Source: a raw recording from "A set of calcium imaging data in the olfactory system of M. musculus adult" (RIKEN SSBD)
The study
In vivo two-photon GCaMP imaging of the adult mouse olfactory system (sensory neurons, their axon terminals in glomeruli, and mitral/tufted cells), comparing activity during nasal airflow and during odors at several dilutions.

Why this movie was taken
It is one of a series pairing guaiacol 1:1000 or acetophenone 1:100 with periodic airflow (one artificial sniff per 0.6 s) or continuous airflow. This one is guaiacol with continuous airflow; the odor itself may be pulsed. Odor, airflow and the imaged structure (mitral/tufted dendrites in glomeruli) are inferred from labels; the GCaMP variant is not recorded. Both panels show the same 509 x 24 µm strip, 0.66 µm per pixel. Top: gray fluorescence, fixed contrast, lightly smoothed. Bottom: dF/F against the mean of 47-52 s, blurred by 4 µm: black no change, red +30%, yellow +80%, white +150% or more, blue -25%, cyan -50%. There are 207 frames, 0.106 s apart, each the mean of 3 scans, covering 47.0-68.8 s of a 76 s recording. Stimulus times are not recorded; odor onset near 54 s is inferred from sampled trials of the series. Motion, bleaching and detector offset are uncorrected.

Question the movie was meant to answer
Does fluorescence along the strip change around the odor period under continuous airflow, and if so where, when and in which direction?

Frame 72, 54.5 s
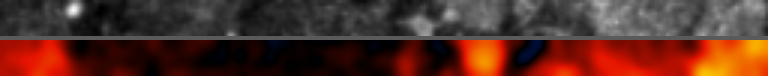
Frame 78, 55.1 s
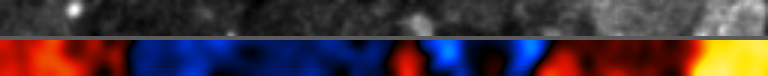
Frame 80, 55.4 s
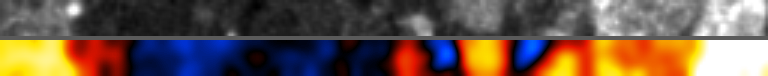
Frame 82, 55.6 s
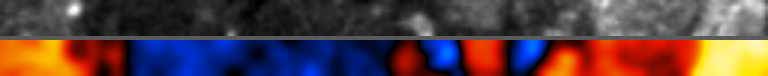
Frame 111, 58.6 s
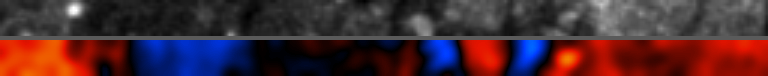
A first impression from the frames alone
Glomeruli surge about every 0.6 s during guaiacol although the airflow is labelled continuous. Seen: about ten surges run from 54.5 to 60.5 s in every excited territory. None of this size occurs before or after, although the airflow label applies throughout. The period equals the artificial sniff interval used in the periodic trials of this series. Inference: pulsed odor carried in steady flow is the simplest pacemaker. Alternatives are mislabelled airflow, odor-gated breathing entering the nose, or a bulbar oscillation that appears only under strong drive. If the odor is pulsed, glomeruli can be paced chemically without mechanical pulses, which bears directly on the comparison the study was built for.

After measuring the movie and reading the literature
Odor pulses likely pace glomeruli in steady airflow
With air apparently flowing steadily through one mouse's nose, smell-processing clusters flashed about every 0.60 seconds only while an odor was on, in four of four trials, most likely because the odor itself came in pulses.

Mitral and tufted cell dendrites in glomeruli are driven by odor and by the push of air. The question is what paces them when the airflow is steady.

What is missing comes first. Nobody supplied odor, valve, pressure or breathing traces, and the pulse period was not varied. Pulsed odor is therefore an inference. One test was no help: with acetophenone, a strip that follows airflow pulses is as rhythmic under steady flow as under periodic flow (0.040 and 0.043 against 0.044).

What is seen is firm. Movie 101 has ten surges from 54.7 to 60.2 s. Their 0.6 s rhythm exceeds 0.1 in 25 of 32 bins during odor and in none before or after. The same confinement to odor holds in 4 of 4 continuous trials. Both periodic trials have the rhythm without odor too, in 24 and 26 bins beforehand. The airflow label is thus credible. A few bins outside odor slightly exceed the null, so a very small residual rhythm remains possible.

The surges keep a fixed delay from odor onset: 0.239-0.257 s on average in the four continuous trials, which random phases would rarely give (p about 0.0001). The delay differs among territories. Free-running breathing is therefore unlikely; an oscillator reset by odor is less so, but it would have to match the external interval for two odors. Under guaiacol the map of surges ignores the airflow map (rho -0.04 and 0.01) and follows the periodic odor map (0.94 and 0.91). Acetophenone maps follow the odor map (0.97 in both), with a weaker airflow correlation (0.37, 0.33) that the shift test does not establish. I put pulsed odor at about 90%, with a mechanical contribution open for acetophenone.

Could processing have made this? Each frame averages three scans, which weakens a 0.6 s rhythm by about 5% and cannot create one. Sampling every 0.106 s could fold a 0.129 s rhythm onto 0.6 s, but periodic flow shows the same period. The excerpt (47-68.8 s) limits the view before and after. Spatial blur may leak weak rhythm into neighbors. Display contrast inflates amplitudes, not timing. Motion rises slightly during odor but is about 0.05 µm.

The finding is real and ordinary. The nearest paper I opened, PMC11001298, imaged bulb glomeruli with fluctuating odor at constant flow; PMC9145232 and PMC8127944 show that bulb output follows odor fluctuations. The likely source, Iwata et al. 2017, was not available, but a citing paper describes the matching comparison. Little is left as new, and all of it comes from one imaged strip.

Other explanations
- Odor valve also pulses the flow (5% as main driver; a minor share is quite possible). For: acetophenone strip as above; acetophenone maps correlate 0.37 and 0.33 with the airflow map (shift p 0.09 and 0.11). Against: guaiacol strip and guaiacol maps; acetophenone maps match the odor map better (0.97 in 2 of 2). Pulsed inhibition could equally give the acetophenone strip rhythm.
- Intrinsic bulbar oscillation reset at odor onset (3%). For: onset locking alone does not exclude it. Against: period equal to the external 0.6 s interval for two odors, and outer-left tissue strongly driven by acetophenone (peak about 3.6) holds only 0.075. That decay may also be saturation or depolarization block, so this is not decisive.
- Breathing entering the nose (1%). Against: lag p about 0.0001 and no rhythm above 0.1 without odor in 4 of 4 trials. Breath-triggered trials are not excluded by lag alone, but would need breathing at 0.600 s.
- Mislabelled airflow (below 1%). Against: 0 of 32 bins above 0.1 before odor in 4 of 4 continuous trials; 24 and 26 in 2 periodic ones.
- Motion, averaging or display (below 1%): see full report.

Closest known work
Nearest paper opened: PMC11001298 (passages). Same: glomerular GCaMP6f imaging, square-wave odor with total flow held constant, Thy1-GCaMP6f animals included. Differs: awake, sniffing, wide-field, intermittency task. What is left as new: only the two-photon view under artificial steady nasal flow, probably the source paper's own design.
- PMC8127944 (passages). Same: mitral/tufted glomerular calcium follows odor concentration. Differs: natural plumes, awake.
- PMC9145232 (passages). Same: mitral/tufted cells follow 2-20 Hz odor pulses at constant total flow with blank-valve controls. Differs: electrophysiology, breathing mice.
- PMC3027679 (passages). Same: continuous odor-free nasal flow gives no slow rhythm. Differs: rat, field potentials.
- PMC12506969 and PMC7378796 (passages): cite Iwata 2017; not the same experiment. Iwata 2017 itself not opened.

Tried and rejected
- 'Silent' strip as a general flow sensor: rejected as general; works for guaiacol only, and is small rather than zero there.
- 'No rhythm outside odor': narrowed to 'none above 0.1'. Over 4 continuous trials 1-6 of 32 bins before and 4-8 of 32 after exceed the null, mildly above the 2.7 expected. In x 5-60, 102 before odor is 0.047 against null max 0.036.
- Uniform lag across territories: not found. The far end gives 0.203, 0.219 and 0.169 s in 101, 102, 103; acetophenone outer-left gives 0.36-0.39 s; periodic 99 gives 0.178 s in x 250-380 against 0.241 and 0.251 s in 97 and 98.
- Lag in guaiacol x 250-380 not used: weak rhythm, peak phases 0.07 and 0.58 s, onset a brief separate surge.
- Bottom panel not used for amplitude (clipped at +150%).
- A check output was truncated; missing checks rerun in a check.
- Source paper sought; not found.

